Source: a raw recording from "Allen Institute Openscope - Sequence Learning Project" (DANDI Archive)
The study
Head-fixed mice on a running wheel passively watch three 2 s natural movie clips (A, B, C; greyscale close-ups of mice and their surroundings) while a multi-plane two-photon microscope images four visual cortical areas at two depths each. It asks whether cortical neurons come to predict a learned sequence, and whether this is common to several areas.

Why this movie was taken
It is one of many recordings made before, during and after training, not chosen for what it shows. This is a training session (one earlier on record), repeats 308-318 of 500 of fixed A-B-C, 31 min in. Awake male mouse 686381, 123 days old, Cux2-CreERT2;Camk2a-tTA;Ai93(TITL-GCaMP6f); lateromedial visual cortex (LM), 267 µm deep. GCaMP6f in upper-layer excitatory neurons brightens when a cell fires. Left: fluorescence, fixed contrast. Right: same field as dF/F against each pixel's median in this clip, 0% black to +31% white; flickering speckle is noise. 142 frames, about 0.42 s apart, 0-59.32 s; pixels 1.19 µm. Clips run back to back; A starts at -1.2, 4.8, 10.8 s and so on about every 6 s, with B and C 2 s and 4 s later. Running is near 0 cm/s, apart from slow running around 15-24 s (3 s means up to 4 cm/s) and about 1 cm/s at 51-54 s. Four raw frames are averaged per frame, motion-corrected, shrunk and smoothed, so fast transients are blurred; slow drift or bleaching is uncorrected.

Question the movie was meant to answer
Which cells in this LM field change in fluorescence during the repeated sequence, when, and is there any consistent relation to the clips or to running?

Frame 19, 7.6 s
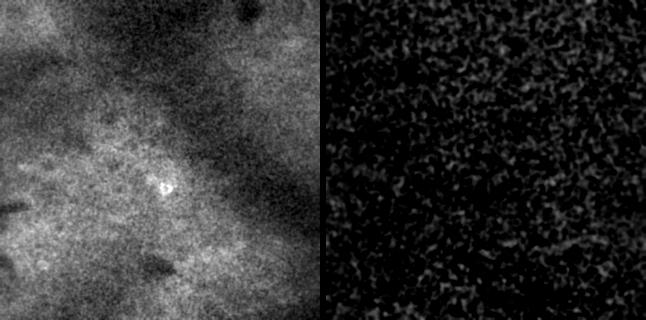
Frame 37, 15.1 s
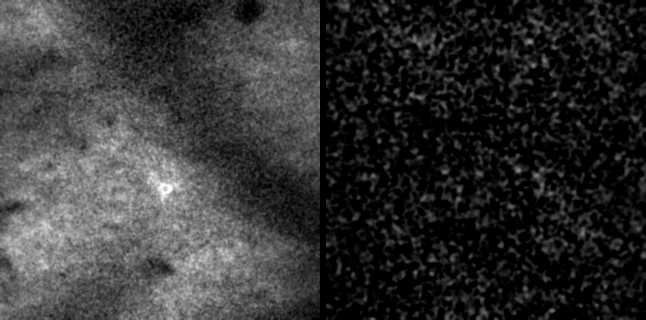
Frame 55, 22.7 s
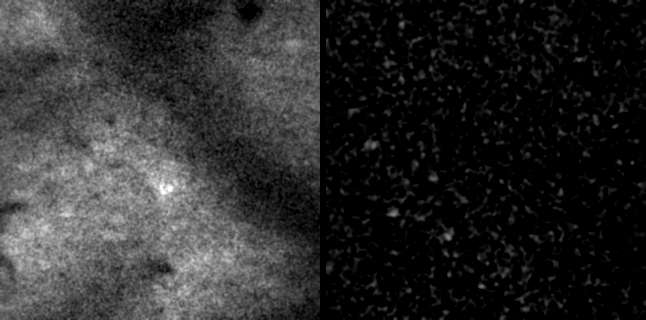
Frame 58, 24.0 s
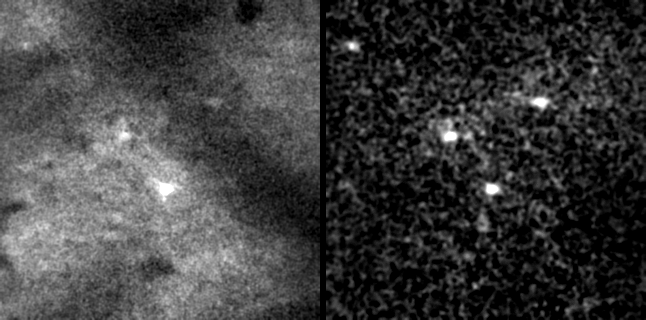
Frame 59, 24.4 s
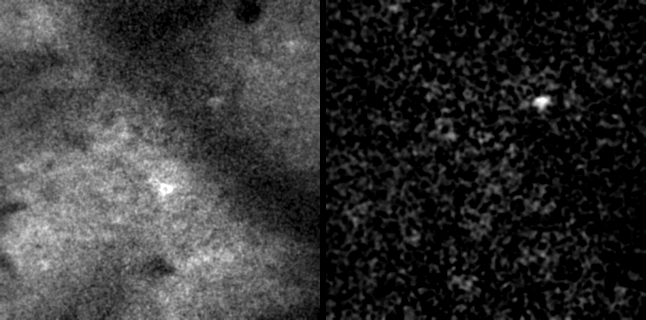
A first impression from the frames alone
One LM neuron fires at all ten C-to-A switches, sometimes before A begins. Seen: the same position rose about 20-45% at every switch, clearly so at 16.8, 47.1 and 58.9 s, while most of the field stayed near baseline. It was already faintly up before A at 22.7 and 46.7 s. Known: layer 2/3 cells usually skip many repeats of a natural movie, so ten in ten is unusually dependable. Inference: late-C content is the simplest drive. In the pre-training shuffled recording, position-matched activity came after only three of five Cs and also on grey, so training may have raised its reliability or added a predictive part. The sample is too small to decide.

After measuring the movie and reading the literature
A visual neuron fires when clip C ends
One mouse visual-cortex cell lights up as the same film clip ends on ten of ten repeats, and it already did so on three of five showings before training, whatever clip came next, so this looks like ordinary picture-driven firing rather than a learned prediction.

Two tests that a predictive claim needs cannot be run here: omission of A after C, and onset at the native frame rate. C followed by grey, which would separate C content from C offset, is also missing.

In this lateromedial field one upper-layer neuron is very dependable. A small soma with a short process brightens 24-46% at ten of ten C-to-A switches and barely crosses 10% at one of twenty others. It is cell-shaped and visible in the fluorescence panel. Motion correction, averaging, smoothing and a clip median were applied, but they cannot create a compact event locked to one phase. Averaging does limit timing, and the one-minute excerpt limits counts.

The claim that it sometimes starts before A is not shown. Two of ten switches have a weak early frame, but each frame averages 0.42 s and may straddle A onset. The spread of fitted onsets is no larger than fitting error (0.036 s against 0.047 s). The common onset is 0.14 s after A or about at A, depending on an unknown stamp convention.

The same cell can be found on other days (field r=0.90 to the pre-training day, footprint r=0.96). With clips in random order before training, it fired at three of five C ends, with B, C and B following, against one of 25 other switches (p=0.009). It fired at none of five A onsets, none after C. The onset was the same within error. On the first training day it fired at eight of ten C ends. So neither A nor learned expectation of A is needed.

Ten in ten is not unique either: another cell does the same in late C, and ten of 56 active sites fire on at least 60% of cycles at their own phases.

Several results cut the other way. In the pre-training clip four of seven events were not at a C end. C ends against A onsets alone is not significant (p=0.17). The response is about twice as large on the last day: 35% against 15% and 17% (p=0.010 and 0.0006). Onset is 0.08 s earlier than on day 119, not significantly (p=0.11). A training effect on size is therefore possible, but session time differs (31 against 4 and 11 min), day 119 lies 8 um deeper, and size did not rise from day 118 to 119. Published movie-locked episodes keep their timing across weeks while their strength changes without training (PMC8397750).

No source paper was found and the record reports no responses. I judge this ordinary clip tuning in one cell, with an unexplained change in size.

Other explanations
1. Learned prediction of A as main cause. Against: same phase before training with B or C next; onset not earlier than on day 118 (p=0.80, n=3). For, weakly: onset is earlier than on day 119 by 0.08 s (0.134 v 0.215 s, p=0.11), but the day-119 fit error is 0.12 s per trial. The decisive omission test cannot be run here. About 4%.
2. Pure response to A onset. Against: 0 of 5 at A, and 3 of 5 at C ends not followed by A. About 2%. An A-start contribution specific to C-then-A is not excluded.
3. Training raised gain or hit rate on top of C tuning. For: mean peak 15%, 17%, 35% (p=0.010 and 0.0006 against the last day); hits 3/5, 8/10, 10/10. Against: hit-rate p=0.095 and 0.47; the size did not rise from day 118 to 119; depth was 275 um on day 119; time in session was 4, 11 and 31 min; gain drift without training is published. As a contributing factor about 25% (overlaps with the main explanation).
4. Artefact (motion, light leak, averaging). Against: compact soma, about 2% field-wide change, other cells at other phases. About 1%.
5. Different cells on different days. Against: footprint match. About 3%.
6. Running. Against: speed is about 0 at most of the ten events. About 1%.

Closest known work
Nearest: PMC8397750 (Xia et al. 2021; opened): mouse V1 L2/3 cells fire in brief movie-locked episodes (median 0.66 s), precise in time across weeks while their rate changes. Same: a sub-second event at a fixed movie moment across days, with changing size. Differs: V1, GCaMP6s, one 30 s movie, no sequence training. What is left as new is only that this is one LM cell at a clip boundary during sequence training.
PMC10619982 (Purandare & Mehta 2023; opened): 97% of LGN, V1 and AM-PM cells are movie-tuned, and visual-cortical selectivity survives scrambling. Differs: spike recordings, no A-B-C training.
PMC10849505 (V1 L2/3 ABCD sequence learning; opened): raised activity when an expected element is omitted and a bias to predictive stimulus-locked activity after training. Differs: gratings, omission tests, V1.
PMC10684504 (passive familiarity with a grating; not opened, abstract only).

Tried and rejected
Fixing the frame-stamp convention from field brightness: dark and bright pixels scale together (slope 0.46, mean ratio 0.52), so it is not a clean light leak, and grey-to-clip neuropil onsets were too noisy. Field-wide training gain: cells picked on day 123 mostly fire less on other days, but that is selection bias; a symmetric census was inconclusive (clip-B-reliable ROIs 4/56 trained, 2/102 shuffled). Day 119 lies 8 um deeper and registers less well, so its lower amplitude is reported but not interpreted. Circular shifts of the main trace give 10/10 at one-cycle steps, which only restates periodicity. The per-trial onset fits of a check used a slightly wrong period (6.0107 s); checks repeat them with about 6.0055 s.

